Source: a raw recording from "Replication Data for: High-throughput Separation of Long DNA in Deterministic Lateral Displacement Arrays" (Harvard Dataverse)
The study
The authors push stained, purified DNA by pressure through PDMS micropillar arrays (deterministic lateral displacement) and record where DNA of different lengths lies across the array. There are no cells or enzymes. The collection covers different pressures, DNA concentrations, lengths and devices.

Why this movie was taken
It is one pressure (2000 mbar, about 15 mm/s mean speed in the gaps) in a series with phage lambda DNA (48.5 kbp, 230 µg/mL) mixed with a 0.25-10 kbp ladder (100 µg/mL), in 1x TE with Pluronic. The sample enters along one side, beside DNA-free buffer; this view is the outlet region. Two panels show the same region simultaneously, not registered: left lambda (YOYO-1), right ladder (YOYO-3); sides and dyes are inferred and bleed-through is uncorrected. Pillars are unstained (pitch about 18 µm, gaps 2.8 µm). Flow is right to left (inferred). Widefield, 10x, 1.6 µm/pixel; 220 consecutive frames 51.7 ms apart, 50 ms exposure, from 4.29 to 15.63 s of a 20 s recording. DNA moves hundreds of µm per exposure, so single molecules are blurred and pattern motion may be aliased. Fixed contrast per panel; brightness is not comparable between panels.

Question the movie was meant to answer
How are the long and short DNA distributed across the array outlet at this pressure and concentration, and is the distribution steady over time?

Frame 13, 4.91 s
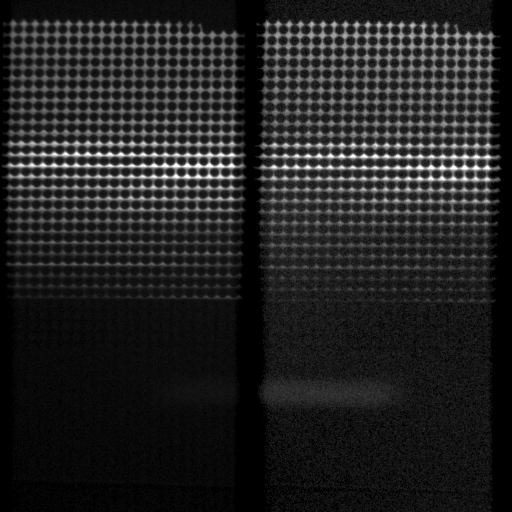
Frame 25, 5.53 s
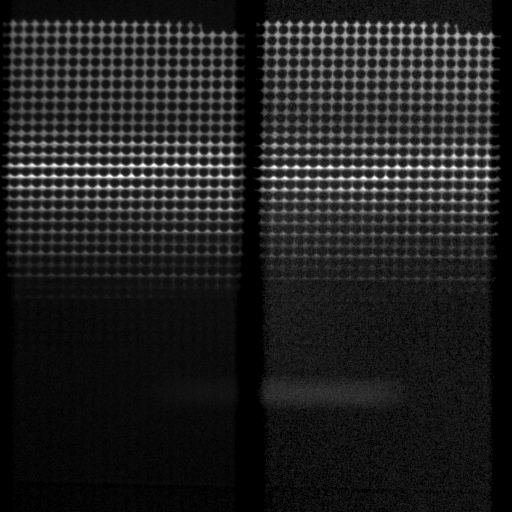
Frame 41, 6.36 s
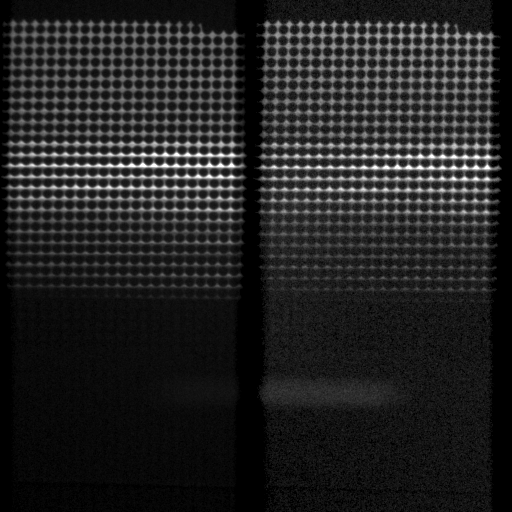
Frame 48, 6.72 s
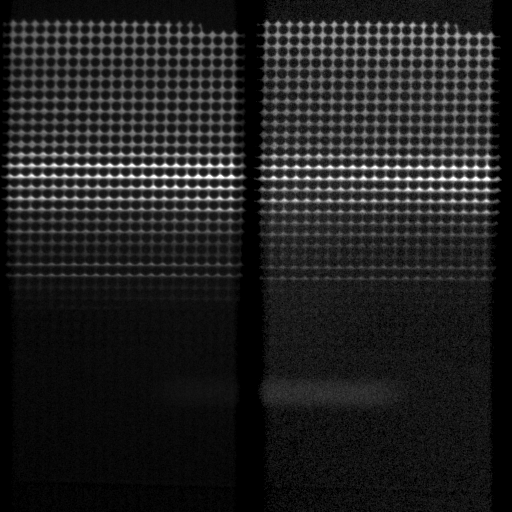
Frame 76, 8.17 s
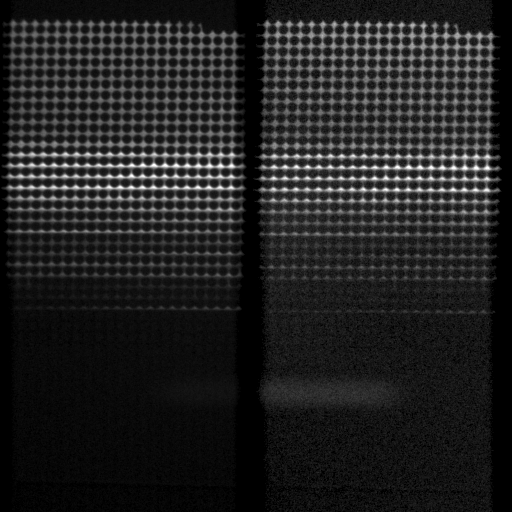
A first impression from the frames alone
Compact DNA patches in the pockets between posts travel about ten times slower than the streams beside them. Seen: DNA brightens the cross-gaps between neighbouring posts in patches a few posts long. By the notes these advance about two posts per frame (about 0.7 mm/s), while tail streams fill most of the view within about one frame. In the notes' 4.91-5.17 s sequence, the patch one row nearer the buffer lies a few posts ahead, so the pattern is oblique. Known: dense DNA in other post arrays collects between posts and forms elastic waves (PMC10893274, PMC10603618). Inference: a slow storage-and-release wave coexists with fast bumped transport inside a sorting array at high speed, apparently only where lambda is most concentrated. Aliasing at 51.7 ms could fake the slow speed if the pattern is periodic.

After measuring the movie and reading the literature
DNA patches creep slowly beside fast DNA streams
In one recording of concentrated DNA driven fast through a field of tiny posts, patches of DNA in the sheltered spaces between posts drift downstream at about 0.7 mm per second in the six DNA-rich lanes, while other brightness changes in the same lanes cross the view about seven times faster.

The decisive test, dilute DNA at high pressure, was not available, so the cause of this pattern is untested. What follows is one movie at 2000 mbar with support from one at 500 mbar.

Concentrated DNA flows through a sorting array of posts. Most runs in open lanes, but successive posts shelter a pocket between them. The first reader saw bright patches in these pockets creeping downstream while the streams flashed across the view. The pixels confirm it. In 6 of 20 lanes tested, all in the dense band, pocket brightness moves downstream at about 2 posts per frame, 0.7 mm/s (interval 0.34-0.86), above every frame-shuffled control. It appears in 10 of 10 time blocks at lag 1, though weakly in some, and survives removal of the strong episodes, at lower strength. Frames 13-19 show it plainly. The patches are oblique: the row nearer the buffer leads by about 2.5 posts. In the same lanes other changes cross 14 posts in about one frame, near 5 mm/s.

Two results narrow the reading. The slow motion is also in the lanes of the dense band, so pockets are not a separate slow system. And at 500 mbar, where the pocket pattern travels in 16 of 16 lanes, lane and pocket slopes at longer lags are not distinguishable in the expected direction.

Could the recording create it? Each exposure fills 97% of the frame interval, so a patch moving at stream speed would smear; simulation with that exposure gives neither the short patches nor the track. Unfiltered data give the same speed. Stage jitter is negligible. The excerpt and narrow view limit how many events and how fast a motion can be measured.

The best explanation is a viscoelastic wave in which pockets fill and shed in sequence. Part of the pocket signal travels even after the neighbouring lanes are regressed out, which favours it over a stream merely changing lanes. But storage and release is inferred: vortices are not resolved, and at 2000 mbar no pocket is seen to hold its DNA in place. At 50 and 10 mbar pockets hold brightness without waves.

The source paper reports unstable streams and a wave crest for longer DNA, blaming viscoelasticity; the text read gives no pocket patches or speeds. The nearest opened paper, PMC10893274, describes accumulation and shedding between posts with oblique waves. What remains new is the slow speed measured beside fast changes. The group's Lab Chip 2023 paper could not be opened and may contain it. Both colour panels show the same patches, so lambda is not singled out.

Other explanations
1. Aliasing of a fast pattern (about 5%). Exposure fills 97% of the frame interval. Simulated patches at 15-22 posts/frame blur to a half-width above 3 posts and lose the track (0.07/-0.10 and -0.02/0.03 at lags 2-3), against 0.19/0.14 observed and a half-width near one post, with correlation 0.25 at two posts. Pulsed light would evade this; the recorded 50 ms exposure argues against, but the illumination mode was not verified.

2. The fast stream shifts lanes and DNA crosses pockets at the shift, no storage needed (about 20%). For: pockets and lanes share the oblique crest. Against: the pocket residual still travels after neighbours are regressed out, though noise in the regressors leaves this incomplete.

3. The dense band is simply slower because it is viscous (about 10% as sole cause). Peak lanes are slower than flanks (4.8 against 5.6-7.3 mm/s), far less than the factor of about 7.

4. Processing, stage, saturation or codec. Filtering and mean removal are excluded (same speed without them); stage jitter <=0.015 px; saturation about 0.05%. Codec was not testable from the decoded PNGs, but it would not give a one-way 2-posts/frame track. It could inflate the standing single-pocket memory at 50 and 500 mbar.

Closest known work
Nearest: PMC10893274 (passages opened). Same: lambda DNA in quadratic post arrays, accumulation and shedding in vortices between successive posts, oblique device-scale waves, and in a sparse array a downstream cascade of shed blobs. Differs: no buffer-flanked sorting stream described; no wave speed relative to flow found in the passages read.
PMC10603618 (passages opened): triangular posts, waves at about 9-10 mm/s with DNA accumulating between pillars. Same kind, different posts; no travel speed compared with flow found in the passages read.
PMC9611613 (source, opened): unstable stream, no pockets.
PMC6368571 (passages opened): elastic wave speed between two obstacles; velocity, not DNA density in an array.
Lab Chip 2023, Strom, Beech and Tegenfeldt (reference 11 of PMC10893274): not found in the open collection, not opened; it may report wave speed.
Left as new: only the measured slow pattern speed beside fast lane changes in a sorting array.

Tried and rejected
My earlier claim that at 500 mbar lanes move at 3.7 posts/frame while pockets move at 2 is narrowed: from lag 1 the lanes do give 3.8 posts, but their slope over lags 2-4 is 2.0 (interval 1-2), no faster than the pockets' 2.5 (2-3). The contrast between pockets and lanes is therefore not shown at 500 mbar. The edge of the 18-post window limits long displacements and biases fast slopes down.

A lag-1 peak at zero displacement at 500 and 50 mbar was suspected to be stage jitter; it survives registration, so it is pocket memory or codec. Flank-lane lag-1 peaks of 8-11 posts are limited by the narrow view and were replaced by transit lags; the 6-post separation was too short to use. Coefficients of variation in a check are invalid at edge columns and were not used. Track detection: one or two reversed-direction hits occur in lanes 11 and 13, so single tracks are weak evidence.

